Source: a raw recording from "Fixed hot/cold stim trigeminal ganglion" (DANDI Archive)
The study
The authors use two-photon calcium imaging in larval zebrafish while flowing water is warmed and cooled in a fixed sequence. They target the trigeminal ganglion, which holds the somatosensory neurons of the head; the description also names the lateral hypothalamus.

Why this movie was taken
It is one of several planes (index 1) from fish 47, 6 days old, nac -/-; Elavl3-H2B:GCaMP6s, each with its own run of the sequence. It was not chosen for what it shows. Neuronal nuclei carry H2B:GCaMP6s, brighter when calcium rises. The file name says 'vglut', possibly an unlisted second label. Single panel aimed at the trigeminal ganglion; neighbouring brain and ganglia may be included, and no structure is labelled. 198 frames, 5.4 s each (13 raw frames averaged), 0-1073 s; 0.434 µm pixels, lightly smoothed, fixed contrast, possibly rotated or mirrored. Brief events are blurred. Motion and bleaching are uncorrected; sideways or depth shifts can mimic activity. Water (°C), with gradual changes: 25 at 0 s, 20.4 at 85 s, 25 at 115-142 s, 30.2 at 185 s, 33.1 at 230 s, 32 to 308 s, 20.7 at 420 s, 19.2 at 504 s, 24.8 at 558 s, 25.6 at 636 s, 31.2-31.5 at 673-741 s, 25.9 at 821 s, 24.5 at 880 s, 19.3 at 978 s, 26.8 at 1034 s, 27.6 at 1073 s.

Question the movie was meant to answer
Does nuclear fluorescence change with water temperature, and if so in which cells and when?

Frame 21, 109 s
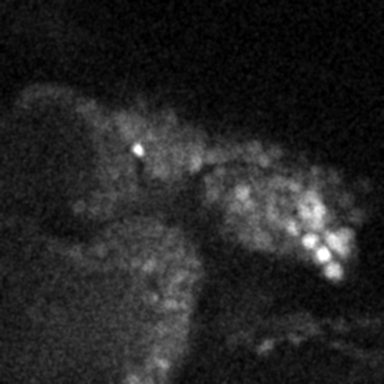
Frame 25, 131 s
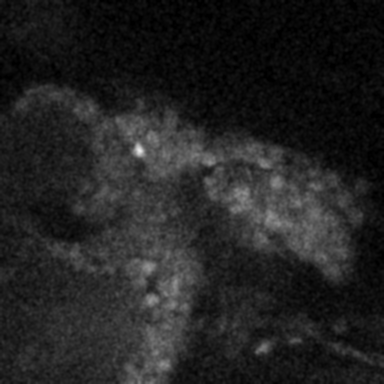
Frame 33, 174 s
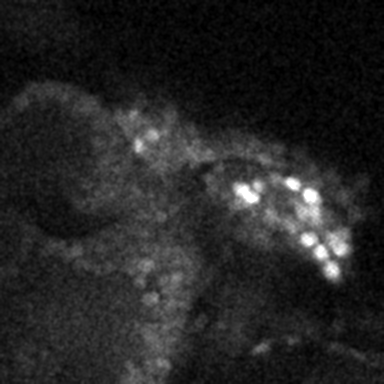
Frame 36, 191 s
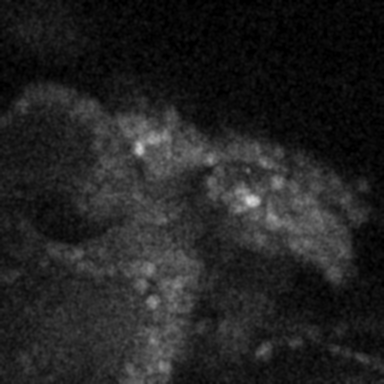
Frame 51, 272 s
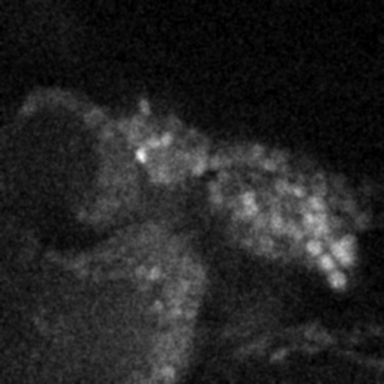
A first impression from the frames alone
A fixed ensemble bursts together and goes dark within about one frame, too fast for ordinary nuclear GCaMP6s decay. Seen: the same tip row and adjacent cluster light up together at 109, 153, 174, 212, 245, 272, 599, 697-703 s and, by my notes, 1024 and 1068 s, and are near their surroundings within one to three frames. Some members stay faintly visible in place between bursts. Established: nuclear GCaMP6s normally decays over several seconds, so near-complete loss in about 5 s is unexpected. Inference: this is either a shared touch or nociceptive input to one skin territory with unusually brief calcium, or real bursts exaggerated by a momentary depth excursion as the fish moves. Heat raises burst frequency but is not required, since the 599 s burst came at a steady 25 °C. Either synchronous coupling in a sensory ganglion or a movement readout would be useful.

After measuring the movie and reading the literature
A ganglion cell group repeatedly flashes together
In a zebrafish larva's head sensory ganglion, largely the same cluster of about ten nerve cells lights up within the same five seconds again and again and rarely does so in cold water; the cause was not tested, though brief movement of the fish is the likeliest one.

The movement cause proposed here has not been tested: no behaviour was recorded, and the nearest proxy, tissue shift against nearby frames, was significant in only 3 of 12 comparisons and in none of three in the main movie.

What is seen is firm. In the lobe farthest from the brain, nuclei at the tip and in an arc behind it brighten within the same 5.4 s frame at all ten listed times and at several others. In each of 14 scored bursts 9-17 of 30 active nuclei take part, and nine join at least 80% of bursts. One correlated member lies outside the lobe.

A focus shift does not explain it. Tip nuclei double, while 26 other nuclei in the lobe rise by 7% and the brain changes by less than 1%. That 7% is above noise; scattered light, weak co-activation or slight motion could cause it. Averaging the raw frames could merge a sequence into apparent synchrony, but could not create selective bright nuclei.

Of five other movies, three show a recurring clustered ensemble and one, the neighbouring plane of the same fish, shows the same array (map correlation 0.97). Plane 3 and fish 42 are looser; fish 60 lacks it; plane 4 is unclear. That is two of three fish.

The 'too fast' claim is undecided. Under half of the main movie's bursts are dark by the next frame, and three last two frames. Across four movies, about half of 47 events fall faster than a 3 s decay would allow. That points to a decay shorter than 3 s in warm tissue, but the 3 s value (PMC9095721) is no nuclear reference at these temperatures.

Heat is not required, with bursts at 24-25 °C and at 21 °C in plane 3. Yet 2 of 53 pooled events fell below 22 °C, against 12.6 expected. This pool was chosen afterwards and covers two fish; singly, one of six movies is significant. Plane drift may add to the cold silence.

At about 32 °C the cells flash separately rather than staying on, which resembles a discrete act. Touch or skin strain during movement is my best inference, at 45%. Intrinsic or efferent synchrony, flow pulses, other afferents and direct warmth remain open.

The record reports none of this. The closest paper opened, PMC10423815, notes unexplained spontaneous trigeminal transients in paralysed fish, so movement cannot explain all such activity. What remains new is the recurrent clustered ensemble. Tail tracking or paralysis with raw frames would decide its cause.

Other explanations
(1) Depth excursion or misregistration, about 4%. Against: tip +105% v other lobe nuclei +7%, brain -0.3%; in the four planes of fish 47 sampled, tip nuclei at rest are 1.5-2.15x brain v 3.9-5.9x at bursts (burst value is a maximum over bursts, so biased up; plane 2 not available). For: other lobe nuclei also rise a little in 13 of 14 bursts, and some tissue shift exists.
(2) Direct thermal activation of these cells, about 12%. For: cold avoidance. Against: bursts at 24-25 °C (109, 599 s), at 23.6 °C in plane 0 and at 21.5 and 21.2 °C in plane 3; separate flashes, not a sustained response, at about 32 °C.
(3) Intrinsic synchrony or efferent drive, about 18%. For: movement proxy mostly negative; PMC10423815 suggests both for spontaneous trigeminal transients. Against: no direct evidence.
(4) Water-flow pulses, or lateral-line, facial or other afferents, about 17%. For: burst trains from separate runs align at p<0.05 in 5 of 10 pairs. Against: 0 of 4 pairs between fish, and individual times differ between runs. Ganglia are unlabelled.
(5) Unusually quick calcium clearance, about 4%. For: roughly half of 47 scored events fall below the 16% next-frame floor of a 3 s decay at any onset time (10-11 of 14 in plane 0). Against: 3 s is a general GCaMP6s value from another setting, the tissue here was mostly 24-33 °C, and no nuclear reference in warm sensory neurons was found.

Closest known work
Nearest: PMC10423815 (opened, passages only), GCaMP6s imaging of larval trigeminal and anterior lateral line ganglia. Same: strong 'spontaneous' trigeminal transients of unclear source. Differs: paralysed fish, no temperature; the passages read describe no fixed synchronous group, find no spatial order of response types, and report no trigeminal response to water jets. Left as new: a recurrent, spatially clustered ensemble within one ganglion, in 2 of 3 fish, rarely active in cold.
PMC6947483 (opened): lateral-line transmission suppressed during fictive swimming; opposite sign.
PMC4179717 (opened): touch-pathway interneurons inhibited in self-generated movement; no trigeminal ensemble.
PMC9095721 (opened): GCaMP6s kernel with 3 s decay; kinetics only.
PMC4846379 (opened): trigeminal neurons usually silent, firing one or few spikes to touch.
PMC11839093 (opened): H2B-jRGECO1a decay below 3 s; another indicator.
PMC7729299 (opened): irritant acting on trigeminal TRP channels; no burst data.
PMC5868122 (not opened, abstract only): dopaminergic fibres to sense organs.
Haesemeyer 2018 (cited there, not opened): heat-evoked swimming; a lead only.

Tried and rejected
Focus shift as main cause. Adjacent-plane constantly bright nuclei. Local-control tissue shift: 9 of 12 comparisons not significant. A check step shift: anterior lobe p 0.62, brain p 0.07, eye edge p<0.006. The tau bound for the main movie in a check (1.03 s) is discarded because its lowest ratio is negative from a disturbed baseline; bounds from planes 0, 3 and fish 42 are 1.3-1.8 s from their three lowest events. Ordinary frames of the main movie reached 13 lobe ROIs jumping at once, so the event list is incomplete: 212-218 s, a visible burst, was not scored. The synchrony detector in a check missed plane 0's visible bursts because most ROIs lay in brain; replaced in a check. Averaging of 13 raw frames cannot light selected nuclei, but can make sequential firing look simultaneous, blur brief motion and hide decay. No spliced or repeated frames found.

